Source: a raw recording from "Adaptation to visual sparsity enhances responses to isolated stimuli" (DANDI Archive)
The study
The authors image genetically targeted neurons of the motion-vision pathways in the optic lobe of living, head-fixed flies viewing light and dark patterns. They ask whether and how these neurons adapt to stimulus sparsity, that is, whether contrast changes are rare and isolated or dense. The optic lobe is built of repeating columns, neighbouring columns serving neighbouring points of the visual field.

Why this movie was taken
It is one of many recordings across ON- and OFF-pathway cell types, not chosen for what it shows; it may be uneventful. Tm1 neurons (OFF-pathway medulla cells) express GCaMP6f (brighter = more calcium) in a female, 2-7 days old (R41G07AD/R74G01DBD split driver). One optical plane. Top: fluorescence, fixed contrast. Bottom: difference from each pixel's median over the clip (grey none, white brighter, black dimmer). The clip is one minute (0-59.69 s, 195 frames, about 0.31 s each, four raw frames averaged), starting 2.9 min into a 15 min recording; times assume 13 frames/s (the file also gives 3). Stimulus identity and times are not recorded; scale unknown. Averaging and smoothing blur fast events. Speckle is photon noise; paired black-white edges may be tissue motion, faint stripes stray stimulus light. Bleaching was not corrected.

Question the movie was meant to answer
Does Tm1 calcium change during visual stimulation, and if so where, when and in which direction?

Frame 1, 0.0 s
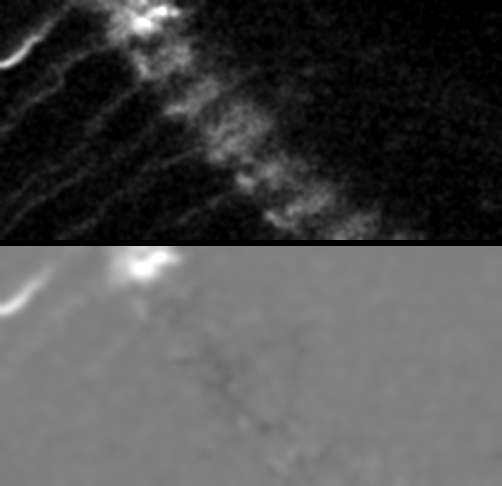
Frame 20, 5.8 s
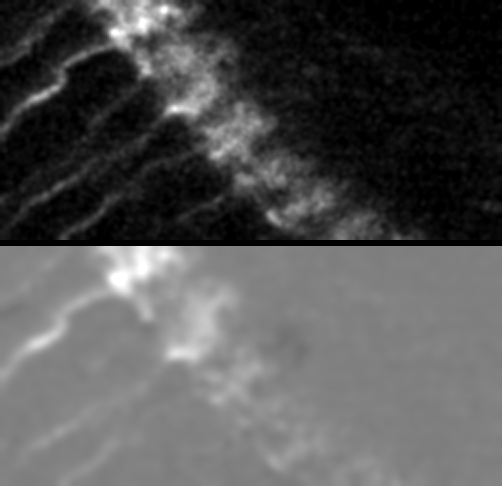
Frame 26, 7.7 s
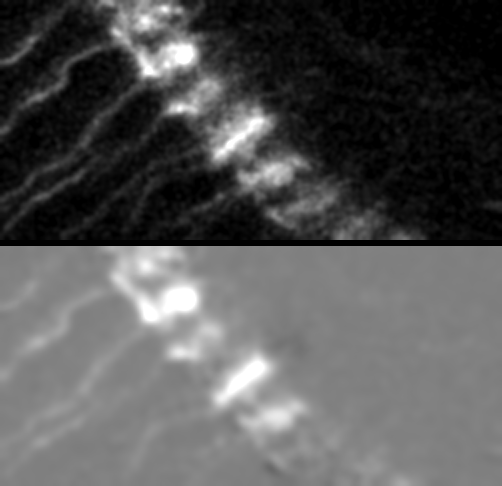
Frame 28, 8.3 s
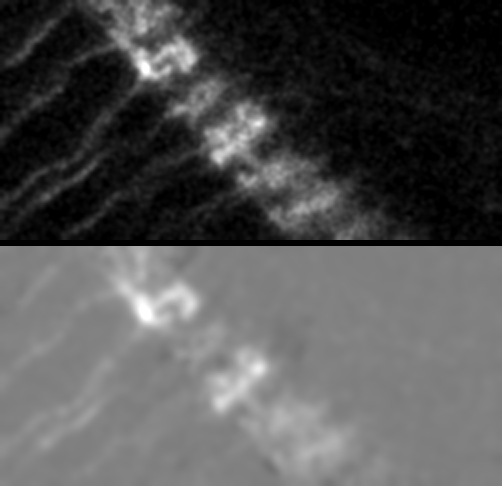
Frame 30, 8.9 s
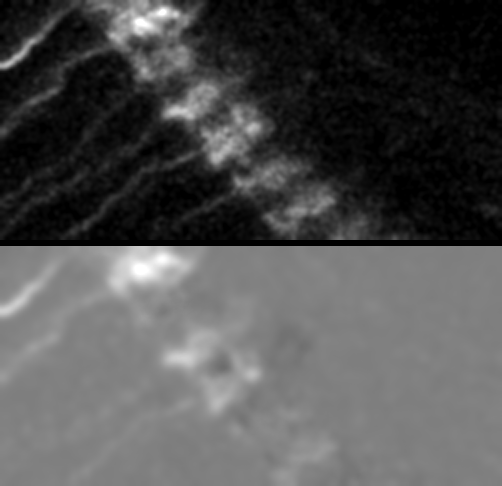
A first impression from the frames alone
Abrupt switch from dense, multi-column calcium bursts to sparse, shorter events. Until about 24.9 s several columns load in overlapping bursts (4.9-9.8, 12.6-17.5, 22.8-24.3 s). Afterwards the row is mostly flat, with isolated events at 36.9, 39.1, 40.3, 42.8 and 55-57 s. Resting fluorescence falls little (earlier measurement in the notes), so bleaching is a poor cause. The change looks like a step, not a slow decline. Inference: a switch to a sparser stimulus is the simplest explanation; adaptation or a change in fly state is possible. It bears directly on the study's question, but without a stimulus log it is not evidence of adaptation.

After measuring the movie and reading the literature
Three early Tm1 bursts, then few
In one minute of one fly's recording, three long bursts shared by neighbouring visual neurons fall in the first 25 seconds and only one comparable burst follows, too few, without a stimulus record, to say that anything switched.

The tests that would decide the cause, aligning to a stimulus log and checking the full 15 minutes, cannot be run. What follows is a description plus inference.

Tm1 terminals form a row in which each cell reports darkening at one point in space. The first reader saw a switch at 24.9 s from dense, shared bursts to sparse, short events.

Activity does fall. Seven of seven column-sized regions are active less often after 24.9 s (34% of region-frames before, 7% after), at every threshold, and the axons agree. Bleaching is excluded by flat quiet-frame brightness.

But the fall is a matter of a few bursts. Three long multi-column bursts precede 24.9 s and one follows, at 56 s, with one single-frame event at 42.8 s. Remove those four bursts and activity is equal: 6.0% before, 5.0% after. Episodes involving three or more regions number six before and six after; the early ones last longer. Two of seven regions give their largest response at 56 s, so the cells had not lost responsiveness.

A step fits better than a gradual decline, yet shuffling the record in blocks produces as sharp a change in 5-10% of cases, another measure puts the break at 18 s, and a 33 s gap between long bursts occurs by chance 12% of the time. A switch is therefore not established.

Movement is unresolved. A faint patch beside the row, possibly a focus marker, tracks activity negatively; regressing it out removes about three quarters of the difference, and one matched bin is reversed. Against simple loss of focus, quiet-frame row brightness barely depends on it. A change of fly state that moves the brain stays open, as does the possibility that the patch itself responds to the stimulus.

Neither of two other Tm1 recordings shows such a fall; one of three Mi1 or L3 recordings has a significant change, of another shape.

The simplest inference is that responses followed the visual input, through chance clustering of dark events or a changed presentation. 'Dense then sparse' stimulation is not favoured over the reverse, because the source abstract reports enhanced responses to isolated stimuli.

Averaging and smoothing act equally on both halves and could not create the fall; choosing one minute from fifteen could. The nearest paper opened shows Tm1 responses reduced to 59% by a moving surround. Context dependence is thus known, and nothing here is shown to be new.

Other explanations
(1) Fly state or brain position, about 15%. For: side patch correlates with activity at -0.58 and regressing it out removes about three quarters of the difference. Against: patch may itself respond to the stimulus, in which case regression over-corrects; no behavioural record. (2) Focus drift hiding responses, about 5%. For: same patch data, and one matched bin reversed. Against: quiet-frame row brightness unchanged, large 56 s response. Not excluded, since matched frames are few. (3) Adaptation or surround suppression within the circuit, about 7%. For: a moving surround is known to reduce Tm1 responses. Against: 2 of 7 ROIs peak late, no change outside bursts. Needs the log. (4) Bleaching, about 1%: flat quiet levels.

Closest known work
Nearest opened paper: PMC10256145 (passages read). Same: Tm1, same driver halves, GCaMP6f; a moving surround reduces the Tm1 step response to 59% of that with uniform grey. Differs: known stimuli, surround varied, not temporal sparsity. Source abstract via record: same sparsity question with controlled stimuli; paper not read. PMC11450186 (passages read): Tm1 contrast responses are luminance invariant; differs, luminance. PMC8371135 (passages read): Tm1 responds positively to OFF bars, not ON bars; differs, stimulus-locked. PMC7003801 (tried, not available): content not checked. Left as new: nothing that the evidence shows; only a description of burst timing in one clip.

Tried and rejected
Bleaching (flat quiet-frame levels). Saturation (at most 0.43% of top-panel pixels in any frame). An 8 s trial cycle suggested by eye (best period 5.5 s, p=0.49). Stray light as a stimulus clock (off-tissue signal mainly follows tissue brightness; background subtracted). General loss of responsiveness. Tonic change of activity between bursts (0.060 vs 0.050). Focus matching and patch regression: done, inconclusive. Could not be run: alignment to stimulus log, full 15 min, behaviour. Averaging four raw frames and smoothing blur brief events equally in both halves, so cannot create the difference; the one-minute excerpt can, by catching a chance cluster of bursts. One optical plane cannot exclude depth movement.

